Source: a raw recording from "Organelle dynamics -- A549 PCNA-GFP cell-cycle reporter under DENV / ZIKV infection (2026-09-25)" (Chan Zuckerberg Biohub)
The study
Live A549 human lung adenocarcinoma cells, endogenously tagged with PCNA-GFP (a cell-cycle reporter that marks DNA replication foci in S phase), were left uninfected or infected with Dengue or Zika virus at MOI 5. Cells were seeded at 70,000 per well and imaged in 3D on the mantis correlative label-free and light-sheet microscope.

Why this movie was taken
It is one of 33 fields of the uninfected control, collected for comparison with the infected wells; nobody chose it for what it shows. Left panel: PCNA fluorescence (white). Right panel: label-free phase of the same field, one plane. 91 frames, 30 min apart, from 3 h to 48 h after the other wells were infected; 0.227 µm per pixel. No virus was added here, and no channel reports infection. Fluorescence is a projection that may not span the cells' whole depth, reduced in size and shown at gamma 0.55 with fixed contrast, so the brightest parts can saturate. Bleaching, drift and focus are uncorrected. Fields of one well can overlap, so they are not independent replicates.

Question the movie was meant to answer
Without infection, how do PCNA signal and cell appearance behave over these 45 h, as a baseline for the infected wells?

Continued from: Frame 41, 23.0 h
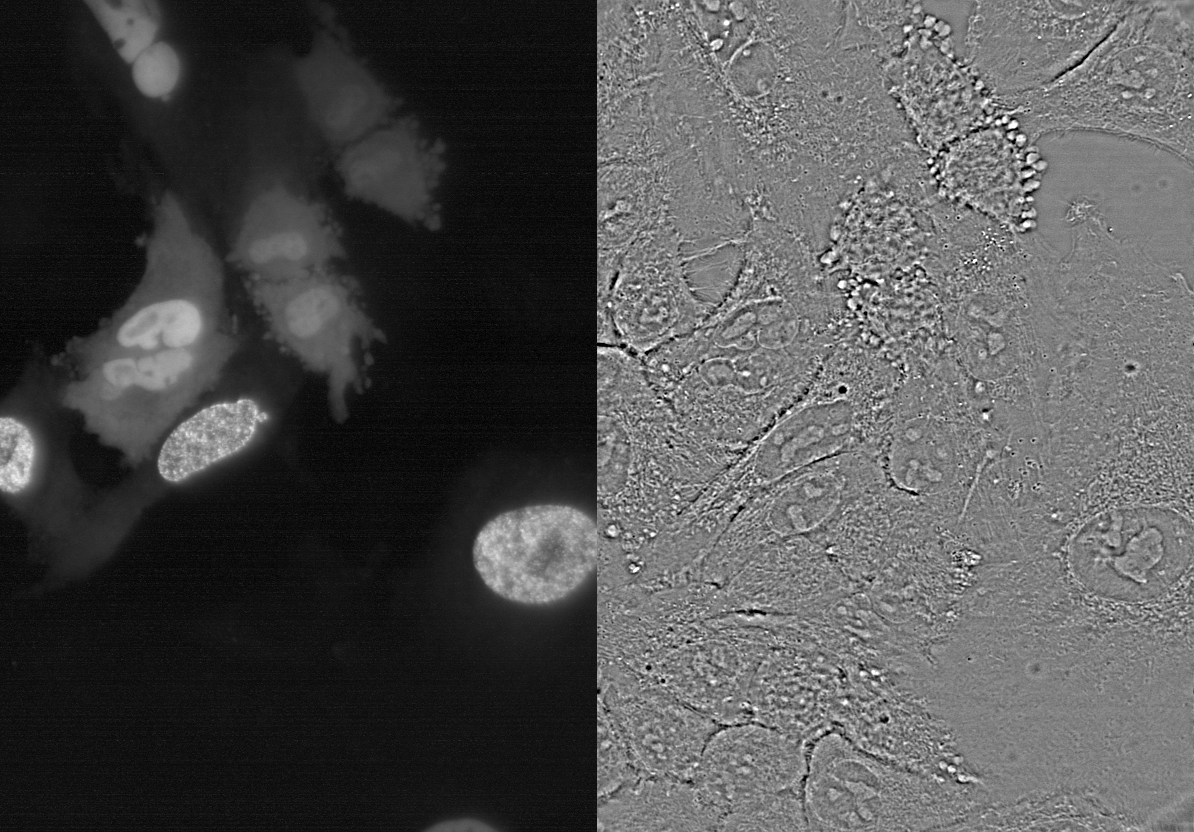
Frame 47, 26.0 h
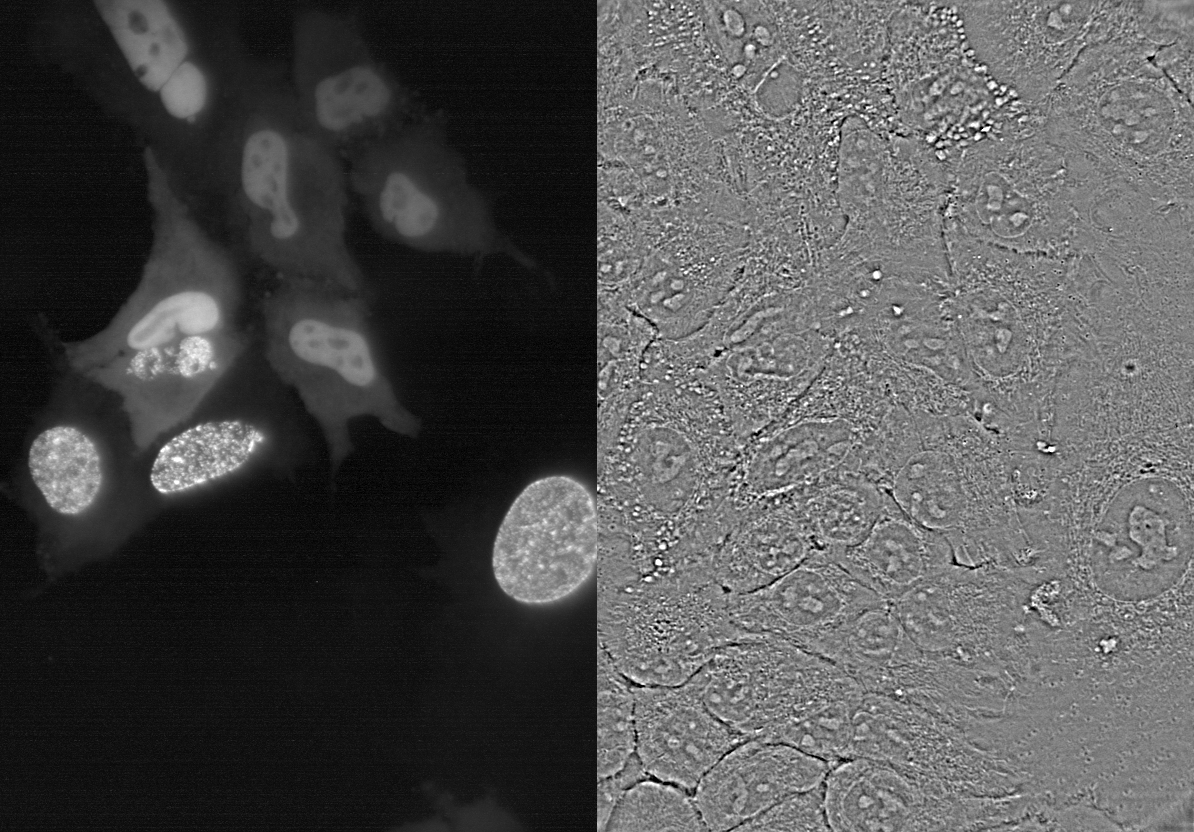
The abnormal lower nucleus loses its envelope barrier again and then loads PCNA onto its chromatin. Its contrast collapses at 24.5 h; foci emerge at 25.0 h and brighten through 26.0 h. The bound clamps stand out even though soluble PCNA has leaked away, which favours rupture over simple import failure. At 25.0 h the cytoplasm on its own side brightens clearly, while that beside the smooth upper nucleus hardly changes, so the released PCNA seems confined to one of two overlapping cells. The lobed daughter is therefore probably entering S phase alone, about 7 h after its birth. Repair synthesis at damaged DNA could also load PCNA, and PCNA alone cannot separate these.

The cell at the lower edge, which finished replicating at 21.5 h, is rounded by 24.0 h and has become two blebbing daughters by 24.5 h, a G2 of about 2.5 h. The four daughters born at 23.0 h respread into G1, with diffuse PCNA and re-formed nucleoli. One daughter's nucleus stretches and narrows into a small lobe, probably under cytoskeletal force during spreading.

The elongated cell's foci enlarge against a darker nucleoplasm, suggesting mid-to-late S after about 12 h. The large nucleus still replicates, with PCNA now lining its rim. A cell with little reporter rounds at 23.5 h and respreads by 24.0 h, probably dividing, and spreading cells cover the upper gap.

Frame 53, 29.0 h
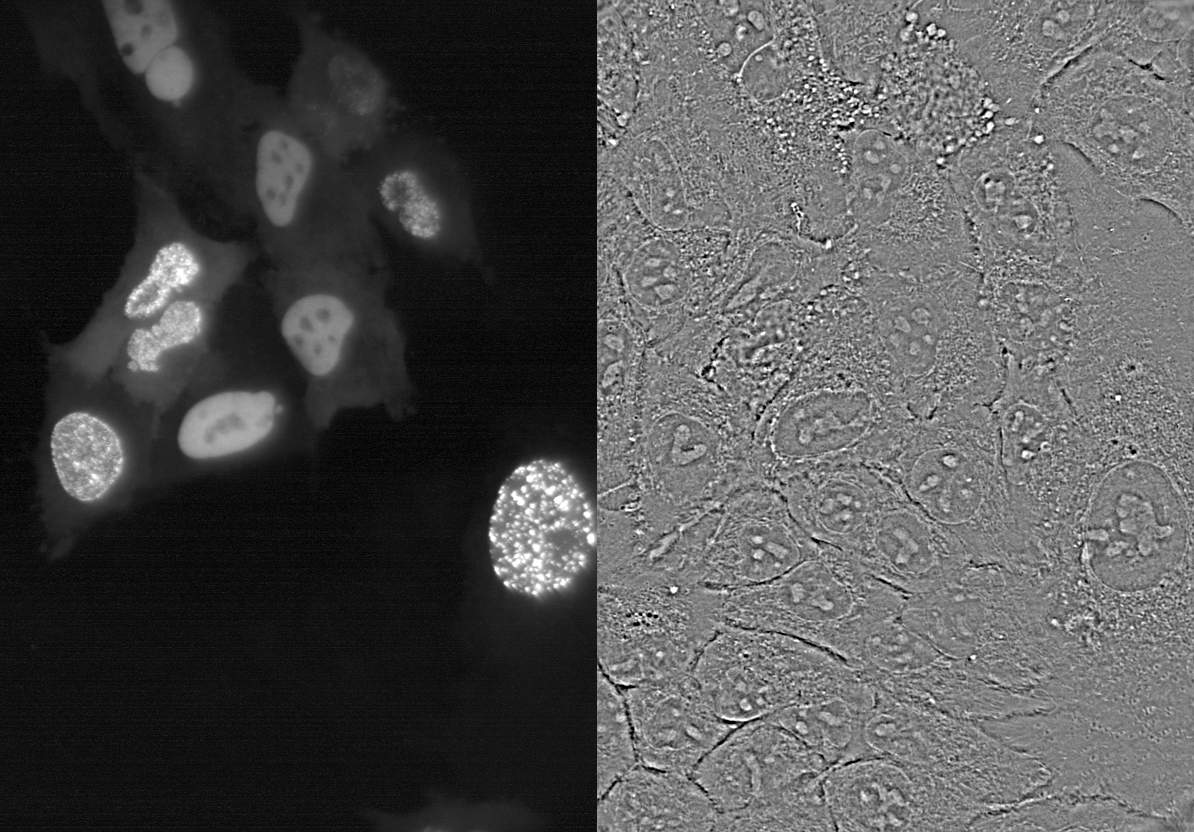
The two abnormal nuclei now both replicate. The upper one is smooth at 27.0 h, mottled at 27.5 h and full of foci by 28.0 h, about 3 h after its lobed sister. The lobed nucleus's foci meanwhile spread through all its lobes, as in an ordinary S phase, so replication explains them better than repair. Sisters often reach G1/S at different times, so the lag needs no special cause.

The elongated cell gathers PCNA into fewer, larger foci by 28.0 h and is almost smooth by 28.5 h, ending an S phase of about 14 h. The large nucleus switches from fine texture to coarse foci, probably late S.

One dim recent daughter gains foci at 28.0 h, after only about 5 h in G1. Its probable sister, whose nucleus carries a side lobe, loses nuclear contrast at 28.0–28.5 h and is faintly speckled by 29.0 h. Neighbouring nuclei stay sharp, so envelope leakage is likelier than a focus change. It repeats the lobed nucleus's sequence: PCNA escapes, then foci appear on the chromatin. The other two daughters remain in G1. A cell with little reporter rounds up at 27.5 h, with two bars inside, probably separated chromatids, and then respreads.

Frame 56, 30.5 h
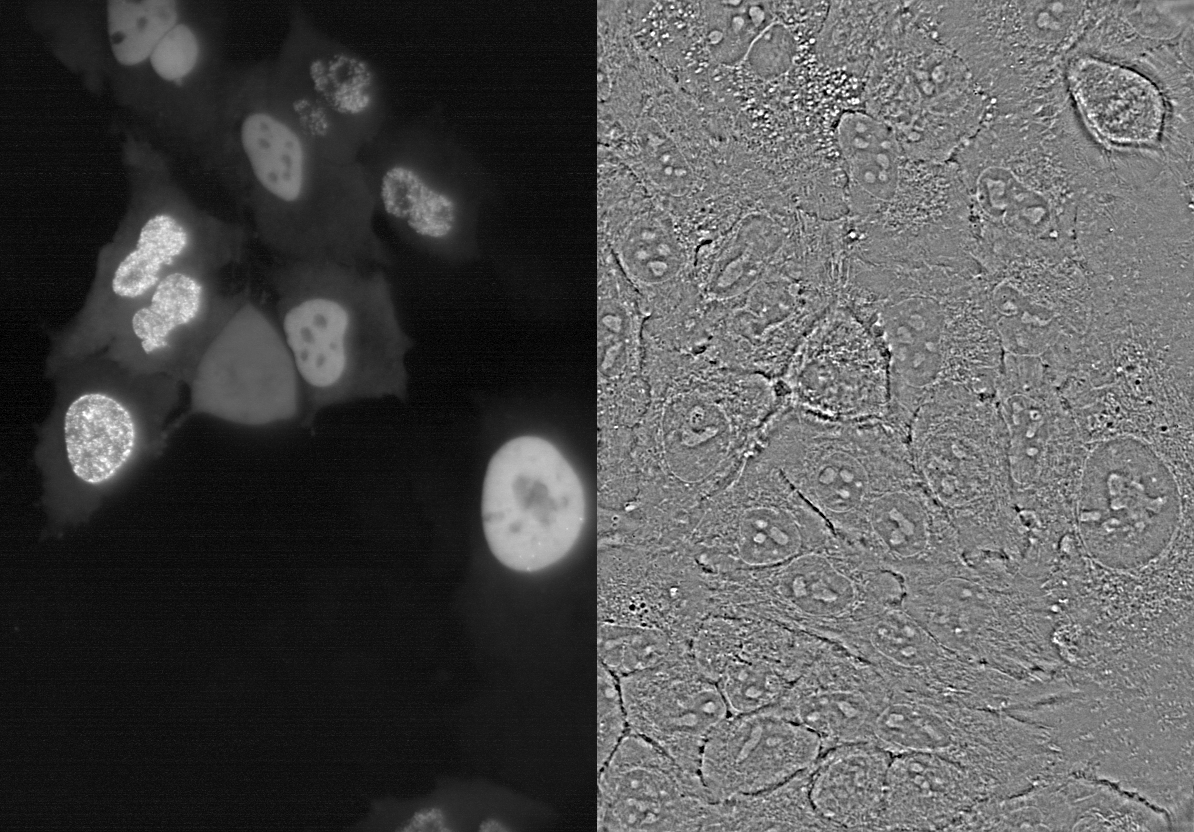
The elongated cell enters mitosis only about 2 h after finishing replication, as three labelled cells did before it. Its PCNA is still nuclear at 30.0 h; by 30.5 h the cell has drawn in and PCNA fills it, so the envelope has broken down. No metaphase plate is visible yet.

The large nucleus ends S phase after about 12 h. Its many coarse foci collapse to a few specks between 29.0 and 29.5 h, so its last replicating domains probably finish and unload PCNA nearly together. If it is polyploid, its extra DNA did not lengthen S phase.

The faintly speckled recent daughter gains strong foci by 30.0 h, so it is replicating. Its dark nucleoplasm favours envelope leakage over a focus change. The small cluster of foci beside it lies where this nucleus had a side lobe, so it is probably that lobe, though a micronucleus remains possible. Both abnormal nuclei remain in S phase.

Two nuclei at the lower edge, probably the daughters born there at 24.5 h, carry foci by 29.5 and 30.5 h, so their G1 lasted only about 5–6 h. A low-reporter cell at the bottom rounds at 29.5 h and is two daughters by 30.0 h. Another, at the upper right, contracts at 30.5 h, probably for mitosis.

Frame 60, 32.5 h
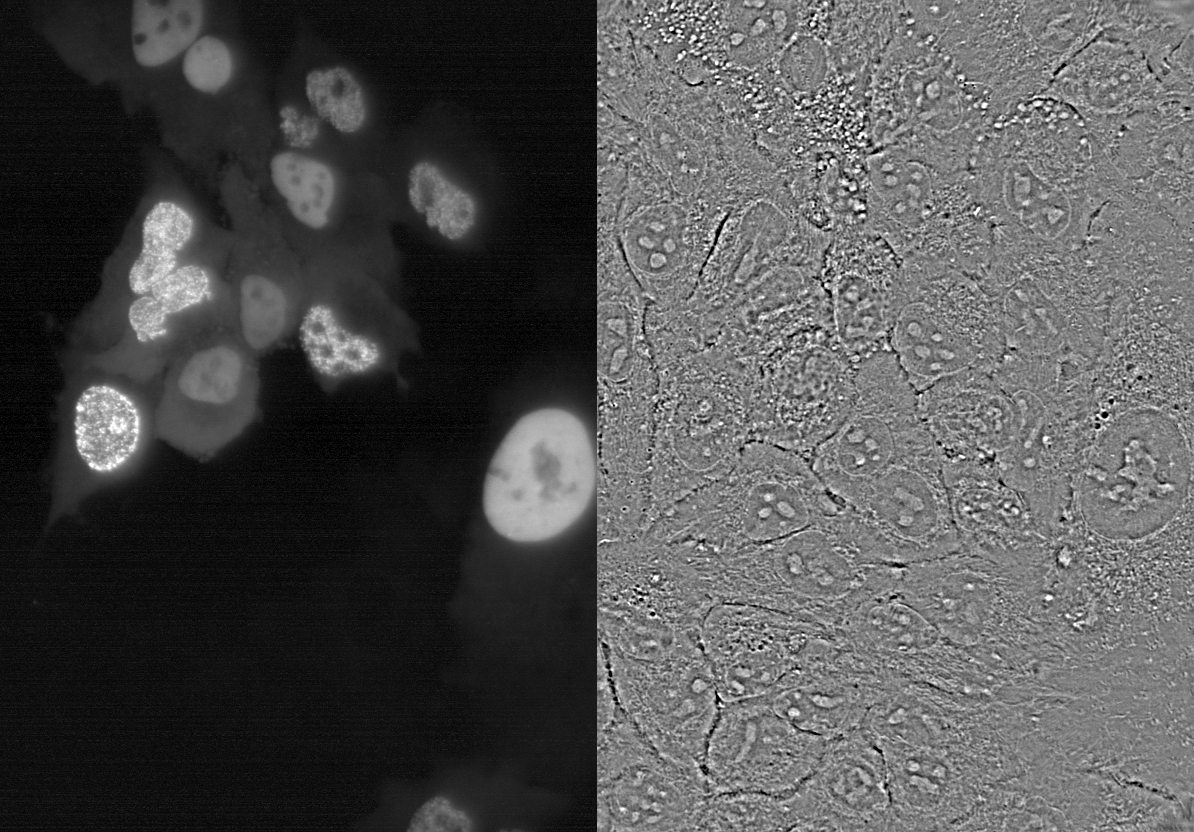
The elongated cell completes mitosis. By 31.0 h it has become two blebbing daughters with PCNA still spread through their cytoplasm, so division takes no more than about half an hour after the rounded stage. By 31.5 h PCNA is visible in new nuclei, and import continues through 32.5 h; the lower daughter still holds much PCNA in its cytoplasm.

Next to them, one of the daughters born at 23.0 h enters S phase. Its nucleus is smooth at 31.0 h, has foci between its nucleoli at 31.5 h and is strongly focal by 32.0 h, giving a G1 of about 8 h. Its probable sister stays smooth, so siblings need not reach the G1/S decision together.

The two abnormal nuclei come into contact while both replicate, as expected if their cells overlap. The large nucleus keeps its nucleoli about 3 h into probable G2, with no sign of mitosis. Two low-reporter cells also divide, the upper-right one by 31.0 h and a central one by 31.5 h, confirming that the upper-right contraction was mitotic.

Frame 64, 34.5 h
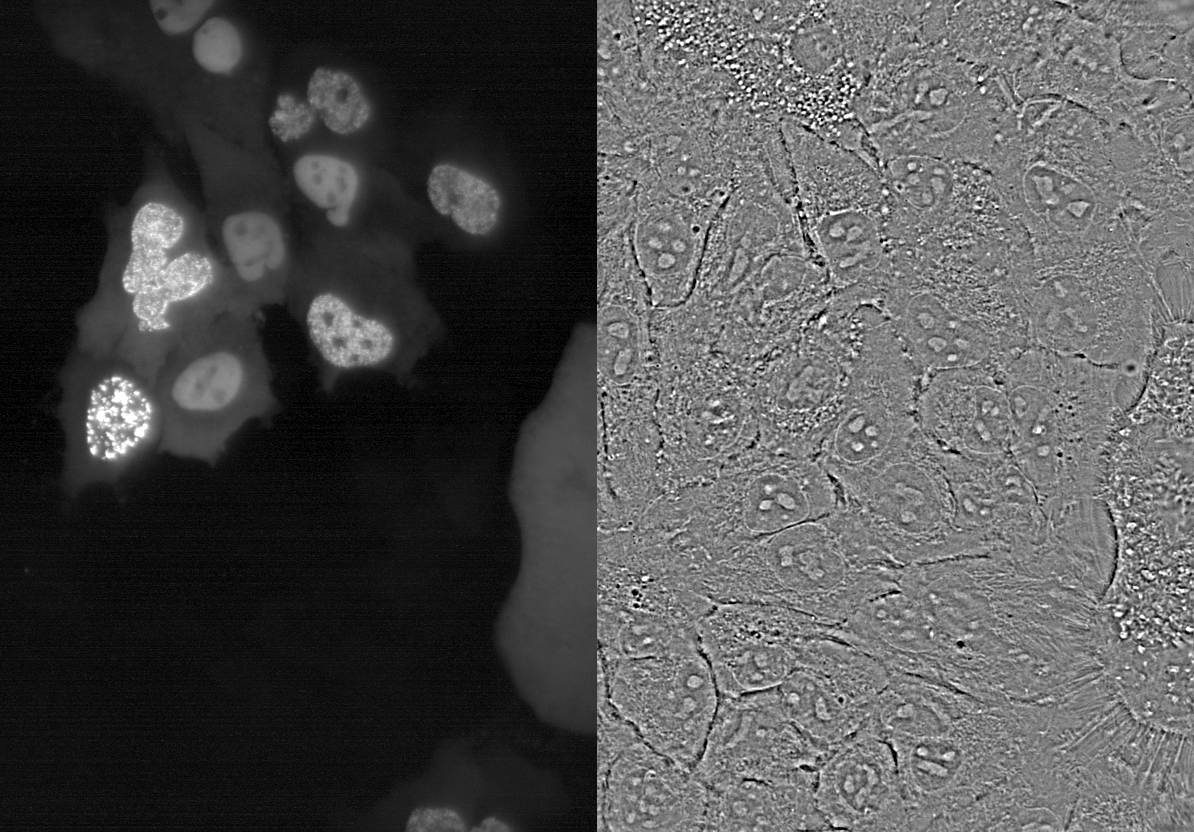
The large cell enters mitosis, so its long smooth phase was not permanent withdrawal from the cycle. At 34.0 h PCNA is still nuclear and nucleoli are visible; by 34.5 h PCNA fills the cell evenly and more dimly, and the cell has drawn in, leaving retraction fibres. A ruptured envelope alone would not explain the contraction, so breakdown at mitotic entry is likelier. G2 lasted about 5 h, within the range of its neighbours. Its chromosomes are not resolved and the field edge cuts it, so whether a possibly polyploid cell builds a bipolar spindle is open.

The bright left-edge cell gathers its foci into fewer, larger clusters by 34.0–34.5 h, consistent with late S phase about 13.5 h after entry. The two abnormal nuclei keep replicating. The lower of the newest daughters slowly gains nuclear PCNA, though much remains cytoplasmic. The smooth sibling born at 23.0 h grows a small nuclear protrusion but no foci. A low-reporter cell at the upper right rounds at 34.0 h, probably for mitosis.

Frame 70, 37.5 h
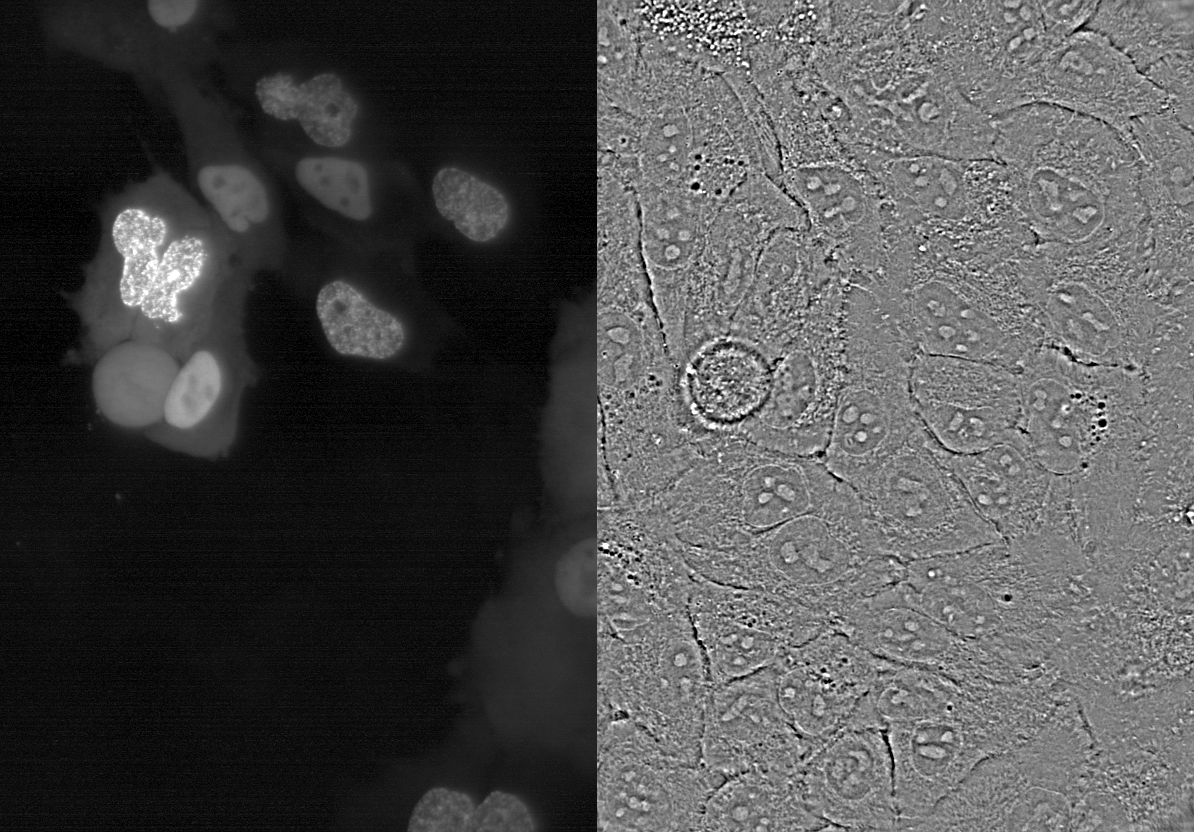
The bright left-edge cell completes replication and enters mitosis. Its PCNA is still in large foci at 35.0 h, but by 35.5 h only a few specks remain in a brightened nucleoplasm, so the last clamps are probably being unloaded into the soluble pool. S phase lasted about 14 h. Nucleoli persist through 37.0 h; by 37.5 h the cell is a sphere with PCNA spread throughout, so its envelope has broken down. Its G2 again lasted about 2 h, the commonest value here.

The large cell divides in two. A dark bar at 35.0 h is probably its metaphase plate; a cleft follows at 35.5 h, and by 36.0 h the daughters respread, with PCNA returning to one visible nucleus. A two-way division is therefore likely, though ploidy and segregation accuracy remain unknown.

Both abnormal nuclei keep replicating, with more rim foci suggesting mid-S. The small cluster rejoins its dim replicating nucleus, supporting a lobe. The smooth sibling's protrusion retracts. Both newest daughters remain without foci, and the lower one's nuclear PCNA continues to rise.

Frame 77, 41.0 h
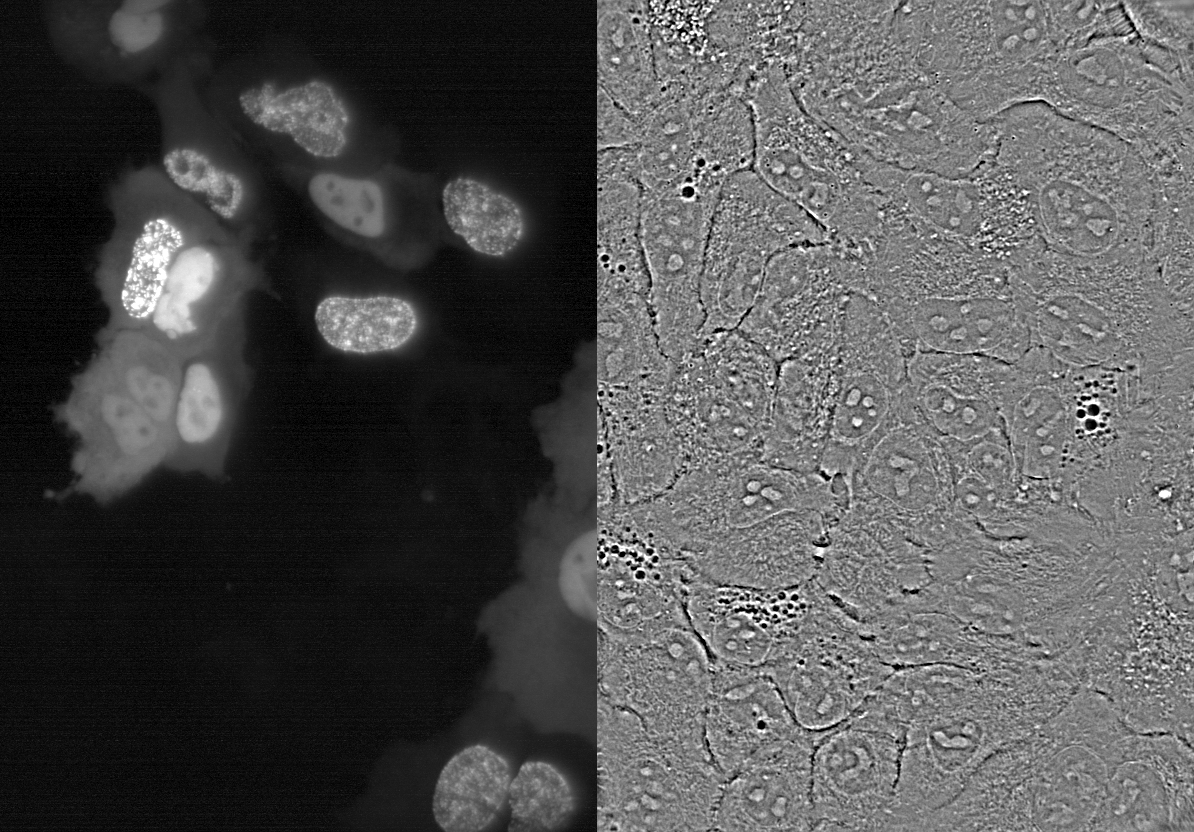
The two abnormal nuclei finish S phase separately. The lobed one still has large clusters at 40.0 h; by 40.5 h a few remain against a brightened nucleoplasm, and by 41.0 h it is smooth, about 16 h after its first foci. Its neighbour, which started 3 h later, is still full of foci. This orderly run from loading to release fits true S phase, so the envelope losses did not stop the lobed daughter copying its DNA, and each cell of the pair keeps its own replication clock.

The left-edge cell divides into two blebbing bodies at 38.0 h, and PCNA returns slowly to two nuclei with nucleoli: 2 h after division one nucleus holds only about 1.6 times the cytoplasmic signal. The nuclei now lie close together in what looks like one cytoplasm; overlapping daughters and regressed cytokinesis both remain possible.

The smooth nucleus just above the abnormal pair, the upper daughter born at 31.0 h, becomes mottled at 39.0 h and is clearly focal by 39.5–40.0 h, so it leaves G1 after about 8 h.

Several low-reporter cells carry larger or more numerous perinuclear droplets, probably lipid, showing that this can build up without virus.

